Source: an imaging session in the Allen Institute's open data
# Stronger at a second look: somatostatin cells in mouse primary visual cortex

When one picture replaced another in front of this mouse, the somatostatin cells of its visual cortex did not give their best response. They gave it at the next few flashes, once the picture was no longer new and the mouse had already made its choice. How much they gave depended steeply on arousal, in an animal that almost never ran. Arousal alone, with a blank screen, had little visible effect on most of them.

Two cells in the same small patch followed other rules. They were nearly silent through an hour of pictures, then burst at one or two precise moments of a film, whether the mouse was restless or still. These observations come from twelve cells in one mouse on one day.

## The circuit and the experiment

Somatostatin (Sst) cells are inhibitory neurons that mainly target the dendrites of excitatory pyramidal cells. Other work has shown that, in the upper layers, they collect excitation from many surrounding pyramidal cells, through synapses that strengthen during a train of spikes. Their inhibition therefore tends to arrive late and to reflect sustained, widespread activity. They are themselves inhibited by a second class of interneuron, the VIP cells.

The twelve cells lay in one plane, 275 micrometres deep in primary visual cortex, probably in lower layer 2/3. The mouse was a male of nearly six months. Its Sst cells carried the calcium indicator GCaMP6f and were imaged 31 times a second. Activity is given as a percentage of resting fluorescence, after removing the glow of the surrounding labelled fibres, the neuropil. A "flash response" is the rise from just before a flash to the period 130–390 ms after its onset.

For an hour, a natural picture flashed for 250 ms every 750 ms. From time to time it changed to another of eight pictures, and a prompt lick earned water. A few flashes were omitted. Five minutes of grey screen came before and after, and the session ended with ten repeats of a 30-second film. The mouse had trained on a different set of pictures. It had met this set in three earlier sessions, so the pictures were recently learned rather than new.

The mouse detected 113 of 171 changes (66%) in the first 51 minutes, with a median reaction time of 0.43 s, and then stopped working. While working, it licked on 4 of 23 sham changes, and often licked too early. The wheel exceeded 5 cm/s for only 0.2% of the task.

Eight cells gave a flash response above 3% to at least one picture. They are called the picture-driven cells below, and averages refer to them unless stated otherwise. The most active cell supplied just over half of their summed flash response.

## 1. The second look beats the first

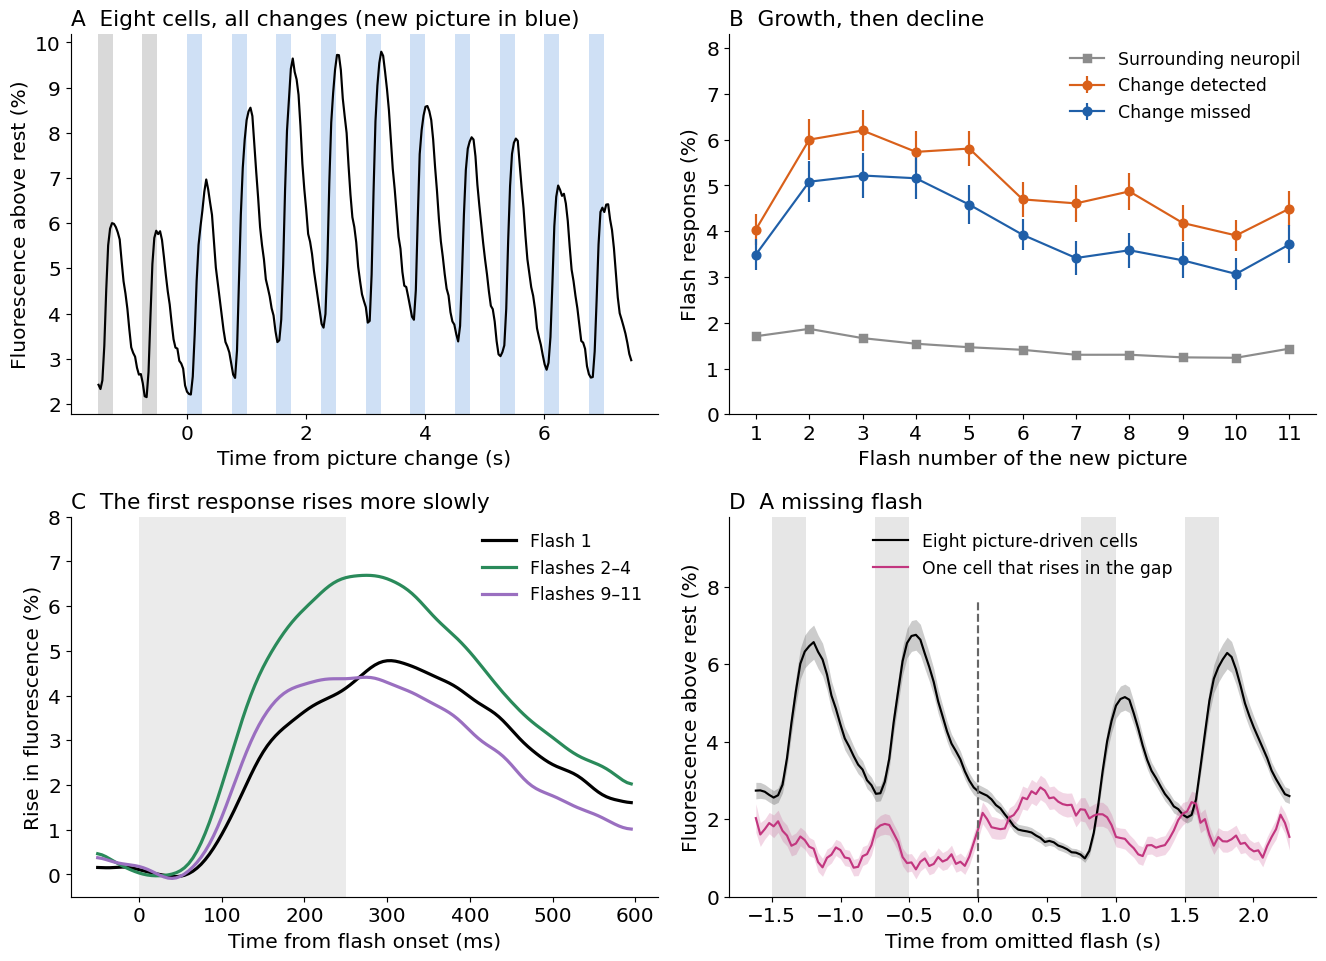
Across 229 changes, the first flash of a new picture evoked a response of 3.7%. Flashes two to four evoked 5.5%, which is 1.47 times as much (95% interval 1.35–1.62). By flashes nine to eleven the response had returned to 3.7% (panels A and B). Sst activity thus swelled for about three seconds after a change, then subsided. Five of the eight cells showed the growth individually, by factors from 1.3 to nearly 4. Without the most active cell, the growth was 1.9-fold and had only partly subsided by flash eleven.

The first response was also slower (panel C). It reached half its peak at 140 ms, against 123 ms for flashes two to four. Late flashes, though just as weak as the first, reached half their peak at 119 ms. The shortfall was greatest at the start: between 90 and 170 ms, the first response was only half the size of the next three.

Reward did not cause the growth. The factor was 1.48 after detected changes and 1.43 after missed ones. It was 1.44 after the mouse had stopped working, when the pupil stayed steady across those flashes.

Two results limit the reading. First, the neuropil showed the later decline but no growth (1.7% for both the first flash and the next three), so the growth may belong to cell bodies or to a subset of Sst cells. With the neuropil left in, the cells' factor was 1.3. Second, leftover calcium can make the indicator exaggerate a following response. In two of four strongly driven cells, the first response was indeed larger if the previous picture had also excited the cell. Yet three of the four still showed growth in that situation, so simple carry-over is unlikely to be the whole explanation.

The strengthening of excitatory synapses onto Sst cells is an obvious candidate mechanism, although it would have to survive half a second of grey. Alternatively, a change may briefly recruit VIP cells, which hold Sst cells back. The slow start of the first response fits either. In layer 4, Sst cells are known to favour familiar gratings over novel ones, and cortical signs of familiarity emerge over the first seconds of viewing (Hayden and colleagues, 2021, Journal of Neuroscience). My guess is that the delay seen here lets a new picture pass through the pyramidal cells before dendritic inhibition reaches full strength.

## 2. A missing flash is mostly just missing input

When a flash was omitted, as happened 180 times, all eight picture-driven cells decayed towards rest (panel D above). They produced no response at the time the picture was due. The next flash evoked about the usual rise, but from a lower starting level and to a lower peak. Allowing for the fading calcium that ordinary flashes ride on, its response was 84% of that before the gap (interval 76–93%). The loss was clearest when the gap fell among the first few flashes of a new picture.

One faint cell outside this group did the opposite. It gave no positive response to any picture, but climbed by 1.5% during omissions, more than in any of 2,000 random sets of ordinary flashes. The climb appeared in both halves of the session, and with or without the neuropil removed.

VIP cells in this task ramp up during omissions of familiar pictures (Garrett and colleagues, 2020, eLife). The silence of most Sst cells would leave them free to do so. The exceptional cell need not be predicting anything. If each picture inhibits it, a longer gap simply gives it longer to recover.

## 3. The picture decides which cells respond, and when

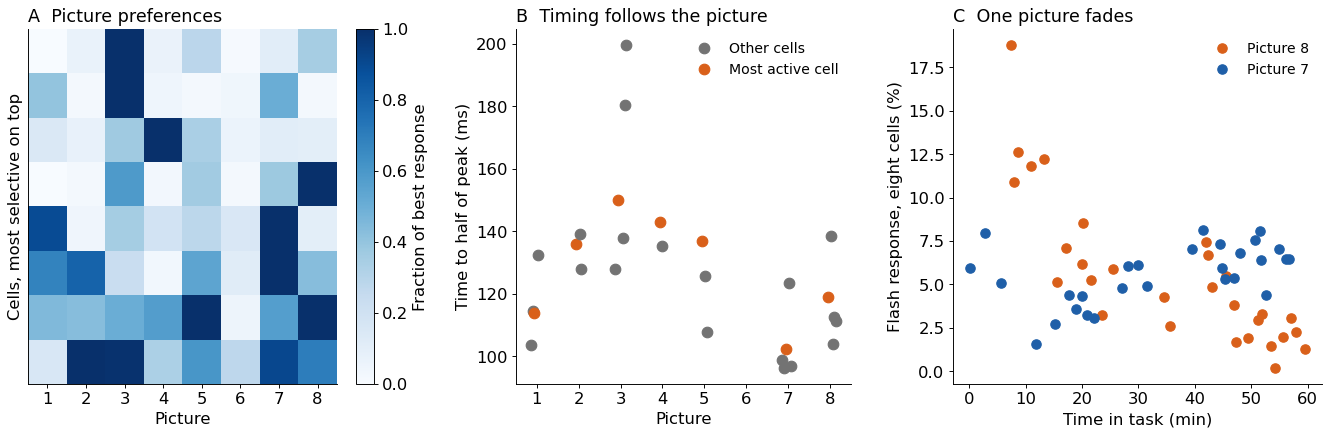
Cells that pool many inputs might be expected to respond to everything, but these were selective (panel A). Five of the eight reached half their best response for only one or two pictures, and the other three for four or five. Six different pictures were the favourite of at least one cell. From a single flash, the twelve cells identified the picture 41% of the time in held-out stretches of the session, where chance is 12.5%. Accuracy was 35% on the first flash and 47–52% on flashes two to six.

The cells also shared a blind spot. Picture 6 evoked an average of 0.6%, against 2.8–5.8% for the others. The mouse still detected 14 of 21 changes to it.

Responses typically began 65–105 ms after a flash, and reached half their peak at between 96 and 199 ms (panel B). Across 27 effective pairings of cell and picture, the picture accounted for 62% of the variation in this time, against 22% expected from shuffling. The identity of the cell accounted for 34%, little more than the 27% expected by chance. The most active cell took 102 ms for one picture and 150 ms for another that drove it about as strongly. Overall, timing was unrelated to response size.

The probable explanation is that each cell samples its own mixture of nearby pyramidal cells, while all look at a similar part of the scene. A picture with strong contrast in that part would recruit the whole neighbourhood early, and one that is blank there would recruit nobody. The pictures themselves were not available to test this.

## 4. One picture lost most of its effect within the hour

Picture 8 began as the strongest stimulus and ended as one of the weaker ones (panel C above). Its response in the flashes following a change fell from 10.6% in the first twenty minutes to 5.0% in the second and 3.2% in the third. Six of the eight cells declined individually.

This was not general fatigue. The average over all pictures moved only from 5.2% to 4.6%. Picture 4 also faded, but pictures 2 and 7 gained, the latter from 4.5% to 6.6%. One cell swapped favourites outright. Its response to picture 8 fell from 15% to zero, while its occasional responses to picture 3 raised that average from 0.2% to 6.2%. The focal plane appears to have drifted, brightening seven of the eight cells, which may account for some of the gains. But a change of focus should scale all of a cell's responses together, and the response to picture 8 halved in the neuropil too.

The inputs carrying particular pictures may have been changing strength, which is plausible for a recently learned set. A duller explanation remains open. The resting position of the eye crept sideways over the hour, which would slide different features across the cells' receptive fields. Elapsed time still predicted the decline after allowing for gaze and pupil size, but time and gaze changed together too closely to separate with confidence.

## 5. Arousal doubles or triples the response without running

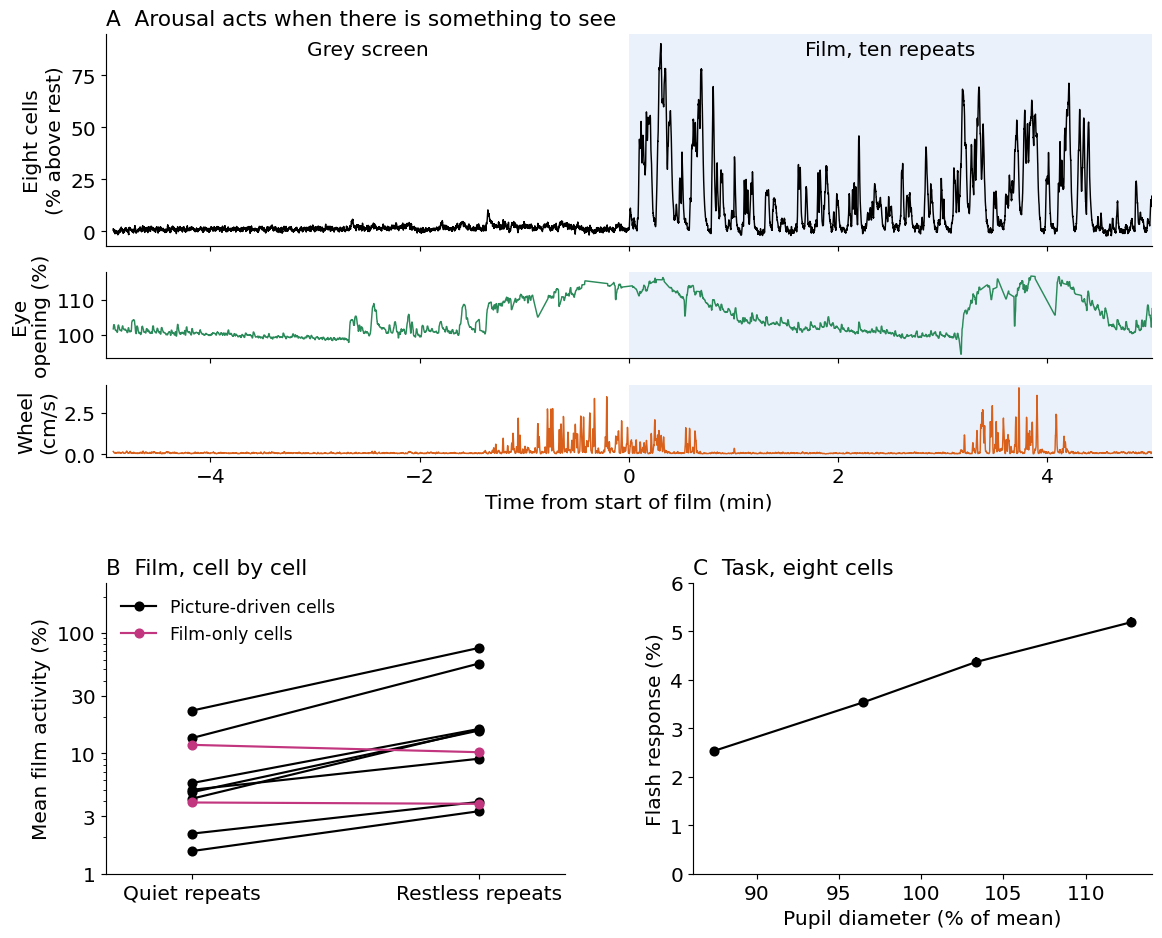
For the same picture at the same place in the sequence, the flash response rose from 2.5% when the pupil was in its narrowest quarter to 5.2% in its widest (panel C). The diameters differed by only 29%. The flash-by-flash correlation with pupil size was 0.31. It remained 0.27 after allowing for gaze, licking, wheel movement and brain motion, whereas pupil records shifted in time never exceeded 0.10. Six of the eight cells showed the dependence individually.

The film supplied a natural experiment (panels A and B). In five repeats the mouse was restless: it nudged the wheel and opened its eye wider. In the other five it sat still. The picture-driven cells averaged 24.2% in restless repeats and 7.4% in quiet ones. Every one of the eight increased, by factors of 1.8 to 4.2. The restless repeats were the first two and the seventh to ninth, so habituation to the film cannot account for the pattern. Even at least two seconds after any wheel movement, activity was 2.5 times that at the same film moments in quiet repeats, and 1.6 times where the gaze was also known to be steady. The comparison does rest on only two restless episodes, and the pupil could not be tracked for about half of that time.

Arousal mattered more than the task did. Once the mouse stopped working, its average pupil size barely changed, and neither did responses to flashes two to four (a difference of −0.3 percentage points, interval −1.3 to +0.8). For a given picture, the early response to a change, at 100–260 ms, did not distinguish detections from misses. A clear difference appeared only afterwards. While the mouse was working, detections dilated the pupil by 16%, against 5% for misses, and the next three flashes evoked 2.0 points more. Pupil size accounted for only about a third of this boost, so licking or reward may add to it. Unrewarded bouts of licking were followed by a smaller boost of about one point. These cells seem to register the aftermath of an action more than the decision behind it.

The simplest account is that aroused pyramidal cells respond more strongly and Sst cells inherit the increase, perhaps helped directly by acetylcholine. A wider pupil also admits more light, and that contribution cannot be excluded here.

## 6. With nothing to see, the group falls nearly silent

The last 80 seconds of grey screen held another restless episode, with an eye opening as wide as in the restless film repeats (panel A above). Seven of the eight picture-driven cells showed no clear response to it. They averaged 0.9% during quiet grey and 1.0% during restless grey, both at the floor of the measurement. Only the most active cell rose, from 1.2% to 8.0%. That was far below its 56% during restless viewing of the film.

The mean correlation between pairs of these cells was 0.49 during the film and 0.22 during the task. On grey it was only 0.04–0.07, because most cells left little but measurement noise to correlate. No large collective bursts appeared, although sparse single spikes would have escaped detection.

In these calcium signals, arousal therefore acted mainly as a multiplier of visual drive. Pakan and colleagues (2016, eLife) found that running raises Sst activity during visual stimulation but hardly at all in darkness. On a lit grey screen, running does raise the activity of most Sst cells (Dipoppa and colleagues, 2018, Neuron), so fidgeting may be too weak a push, or its effect too small to see here. Either way, the session argues against the simple scheme in which arousal always silences Sst cells through VIP cells. These cells probably fire little until visually driven pyramidal cells lift them.

## 7. Two cells wait for particular moments of the film

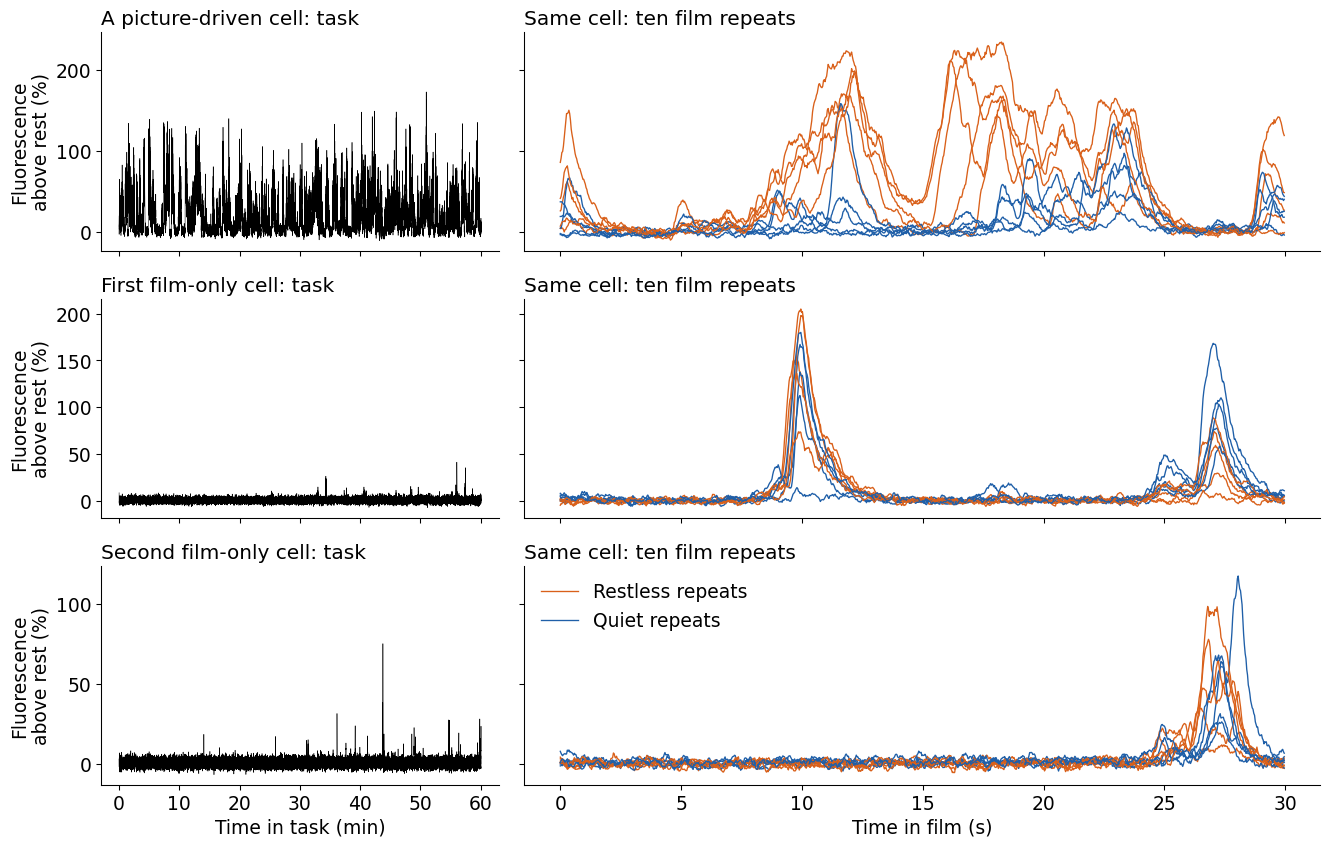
Two cells would have been judged unresponsive from the task. Their best average flash responses were 0.9% and 0.2%, and they produced only five and ten sizeable calcium events in the hour. In the film, the first reached an average peak of 133% about 10 seconds in, bursting there on nine of ten repeats. Both responded at about 27 seconds, where the second averaged 46% and the picture-driven group was nearly quiet.

These "film-only" cells, so called because they ignored the pictures, were the most reliable in the field. Their responses correlated at 0.77 and 0.73 between repeats, against 0.32–0.57 for the picture-driven cells, which reached 0.45–0.75 among restless repeats alone. The two cells stayed above half their peak for only 5–6% of the film. Restlessness did not amplify them: their activity in restless repeats was 0.87 and 0.98 times that in quiet ones. This is less certain for the second cell, whose preferred moment sometimes came after the mouse had settled.

They did not need the film to burst. On the grey screen after the task they produced eleven isolated bursts between them, nine during the quiet opening stretch, without recruiting the picture-driven group. They produced none on the grey screen before the task, although the first cell was dimmer then. Both also burst about a second after the film ended, just after background light dropped across the field, probably because the screen went dark. In the final 16 seconds of the recording, the second cell gave its largest bursts of the session, about 200%.

The film also revealed unused range in the picture-driven cells. One whose best average flash response was 3.9% reached an average film peak of 169%. These brief still pictures evidently engage only a small part of what the cells can do. Continuous motion may supply the sustained input that their synapses favour, and it also gives calcium longer to accumulate.

The two film-only cells may be a separate Sst subtype, or cells tuned to motion or to large changes in brightness that the pictures lacked. They were neighbours at one edge of the field, so they may also share local inputs. They might not be Sst cells at all. This mouse line also labels some fast-spiking parvalbumin cells, about 3% of labelled cells in the upper layers of this area (Hu and colleagues, 2013, Frontiers in Neural Circuits). Activity alone cannot decide among these possibilities.

## What this adds up to

In this patch of cortex, three things strengthened the response of the picture-driven Sst cells: a suitable picture, a second or so of exposure to it, and an aroused animal. They showed little sign of expecting a flash or of deciding a lick. That fits feedback inhibition, which tracks how strongly and how persistently the local network is being driven. No pyramidal or VIP cells were recorded, so the source of the drive and the effect of the inhibition are both inferred. The two film-only cells show that an average over this genetic class can hide members doing something quite different.

